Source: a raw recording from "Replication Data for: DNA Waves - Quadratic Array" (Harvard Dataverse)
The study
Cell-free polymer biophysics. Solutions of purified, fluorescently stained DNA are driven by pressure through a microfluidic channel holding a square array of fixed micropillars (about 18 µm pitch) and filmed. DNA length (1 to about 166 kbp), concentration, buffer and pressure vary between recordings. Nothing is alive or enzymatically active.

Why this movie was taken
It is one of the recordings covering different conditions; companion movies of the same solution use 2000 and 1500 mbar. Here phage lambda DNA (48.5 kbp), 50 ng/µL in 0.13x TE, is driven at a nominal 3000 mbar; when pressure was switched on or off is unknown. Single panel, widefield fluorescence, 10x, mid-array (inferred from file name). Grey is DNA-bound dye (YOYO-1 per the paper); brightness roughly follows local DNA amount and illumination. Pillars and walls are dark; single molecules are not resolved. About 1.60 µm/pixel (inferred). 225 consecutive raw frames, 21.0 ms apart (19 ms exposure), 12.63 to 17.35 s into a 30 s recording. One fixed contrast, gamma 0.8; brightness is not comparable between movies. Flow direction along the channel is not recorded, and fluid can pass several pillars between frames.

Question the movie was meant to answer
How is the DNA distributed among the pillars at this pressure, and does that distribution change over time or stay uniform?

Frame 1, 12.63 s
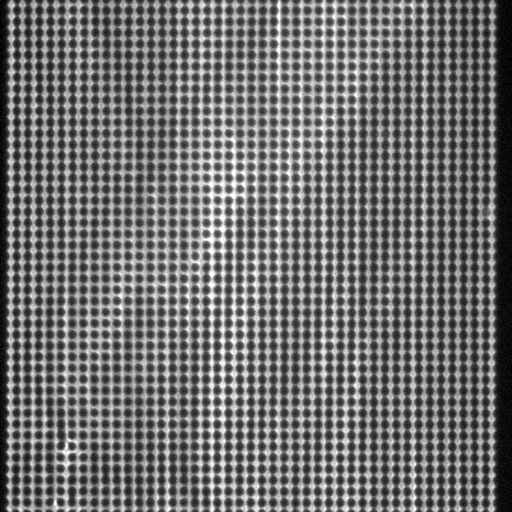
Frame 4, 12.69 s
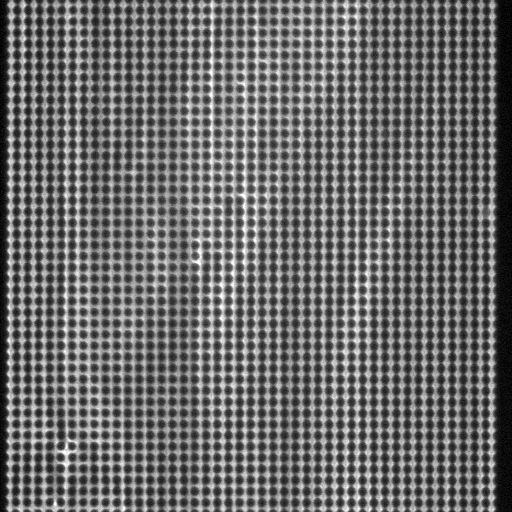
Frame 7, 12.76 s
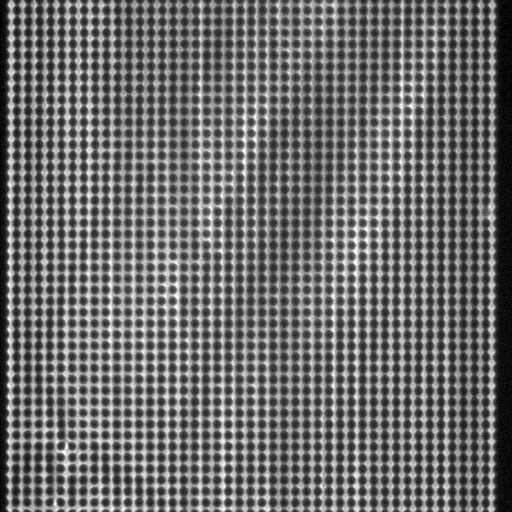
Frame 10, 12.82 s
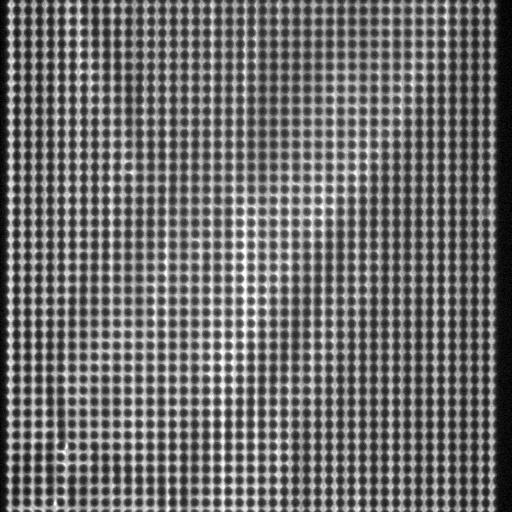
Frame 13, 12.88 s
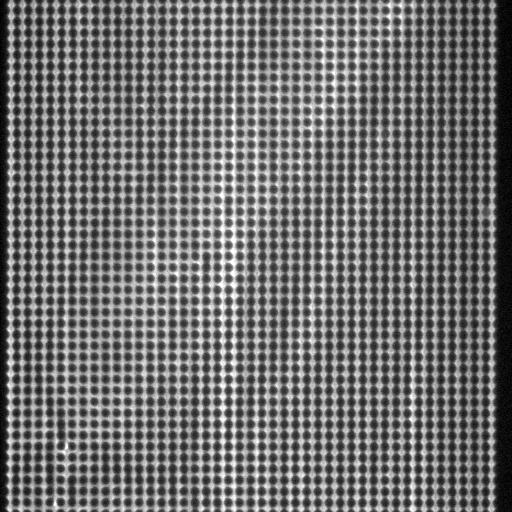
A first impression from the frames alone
Travelling bands repeatedly feed a bright DNA trunk pinned to the same few lanes, with a sharp left edge. Seen: the bands sweep sideways, yet the brightest DNA keeps reappearing in nearly the same lanes (12.63, 12.88, 13.16, 13.98, 14.38, 14.65, 15.16-15.18, 15.33, 15.85, 16.53 s). The trunk often ends on its left at almost the same lane, with a poorer patch beside it (12.69, 15.18, 15.33 s). Below it the oblique band kinks to run along the lanes (12.82 s). A freely drifting wave should not prefer one lane. Inference: the trunk may be the seam where right-side bands meet weaker mirrored left-side fluctuations, or it may be held by a local defect or an inlet streak. The notes mention a trunk in some waves but not that its position is fixed.

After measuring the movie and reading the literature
Bright DNA lanes mostly mark a standing streak
DNA bands sweep sideways through a pillar array over a nearly fixed lane pattern whose sharp left edge keeps its place at three pressures and between bands, which suggests, without proving it, a standing streak from upstream rather than lanes filled by the bands.

Tests that would settle the cause could not be run: no view upstream, reversed flow, static dye or second device. What follows is one field of one device at three pressures.

Seen. At 3000 mbar the brightest lane of the lower field lies in lanes 17-21 in 52% of 225 frames, against 13% for an even spread, and in 11 of 18 wave peaks. The sharp left edge is firmer: lane 17 exceeds lane 16 in 198, 197 and 202 of 225 frames at 3000, 2000 and 1500 mbar. The first reader was right about the edge in all three movies. The dominant trunk is much weaker at lower pressure: only 1 of 11 and 3 of 16 wave peaks are brightest in those lanes.

'Repeatedly feed' is not supported. If bands filled these lanes, the edge should fade between bands. When other lanes are dimmest the step is 0.135, 0.089 and 0.130, no smaller than when they are brightest (0.108, 0.079, 0.068). Lane preference falls to 12% after dividing by each lane's average, but that step is circular and I do not rely on it.

Inferred. Small structure in upper rows follows lower rows by a frame in all three movies once wave modes are removed, so flow probably runs upward in the image. The edge is strongest at the bottom, which is then upstream. A streak entering from outside the field, altered by a lattice anomaly at the same pixels in all movies, fits best, at about 65%. The upstream cause is not seen.

Measurements against this: the step grows with the trunk's own brightness (0.083 to 0.131 at 3000 mbar), partly a selection effect; lanes 19-20 in the middle rows fluctuate 1.22-1.41 times their neighbours in all four quarters at 3000 mbar, though inconsistently at 2000; the brightest lanes shift with pressure; and the lane-profile onset does not sit at one row.

Could processing make it? Averaging alone cannot, since the edge is counted frame by frame; cell integration removes moire. Widefield imaging projects the channel depth, so height differences in the device could mimic DNA amount, and 4.7 s excerpts cannot show slower drift. Broad central brightness may be illumination.

The nearest opened paper, PMC10893274, reports inlet stripes and fabrication defects, and says quadratic-array waves show no local bias. What is left is one field where a fixed lane edge coexists with the waves. The source paper itself was not found. I score it low: probably a device or supply flaw.

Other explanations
1. In-field lattice anomaly mainly responsible, including a dead zone reaching upstream: about 15%. For: lane-profile jumps at rows 17 and 22 at the same pixels in 3 movies. Against: edge largest far from it, at the bottom; contrast of 17-19 over 14-16 falls at row 22. Test needed: view of the rows below the field.

2. Waves genuinely amplified or anchored in these lanes, or a seam of mirrored waves: about 15%. For: coherence is strong right and weak left of it; mid-row excess at 3000 mbar; step grows with trunk brightness. Against: edge persists in wave troughs, 11 of 18 peaks versus 10 of 19 troughs at 3000 mbar, and peaks rarely brightest there at 2000 and 1500 mbar; mid-row excess 0.98, 0.83, 1.18, 1.25 at 2000 mbar.

3. Illumination, moire, drift or bleaching making the sharp edge: about 5%. Against: an 8-13% step over one lane survives cell integration, decorrelates across it, and lane 20 changes between recordings of the same field. The broad central brightness can be partly illumination; no flat-field image exists.

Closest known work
Nearest: PMC10893274 (opened). Same: group, quadratic micropillar array, lambda DNA waves, lane-aligned stripes, inlet explanation, fabrication defects. Differs: 400 ug/mL, 5x TE; stripes described at lower velocity and in the disordered array; quadratic averages said to show no pattern. Left as new: one recorded field in which a fixed lane edge coexists with quadratic-array waves.

PMC10603618 (opened). Same: DNA waves; circular pillars give mirrored orientations with equal probability. Differs: triangular pillars; no preferred lane found in passages read.

PMC9611613 (not opened; abstract opening): DNA sorting in pillar arrays.

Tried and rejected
- Moire: removed by cell integration; edge stays.
- Edge starting at the row-22 anomaly: changepoint of the lane-16 dip is row 24 at 3000 mbar but row 35 in the others; other lanes give large changes too. Dropped.
- Lane normalisation as proof of a static pattern: circular, replaced by the trough/peak comparison.
- Raw lane-averaged correlation for flow direction was wave-dominated; repeated with 10, 20 and 40 modes removed, always upward in 3 of 3 movies at 12 rows. No speed claimed.
- Debris streak directions: too weak and mixed.
- A check output was truncated for 1500 mbar; flow direction there comes from a check.

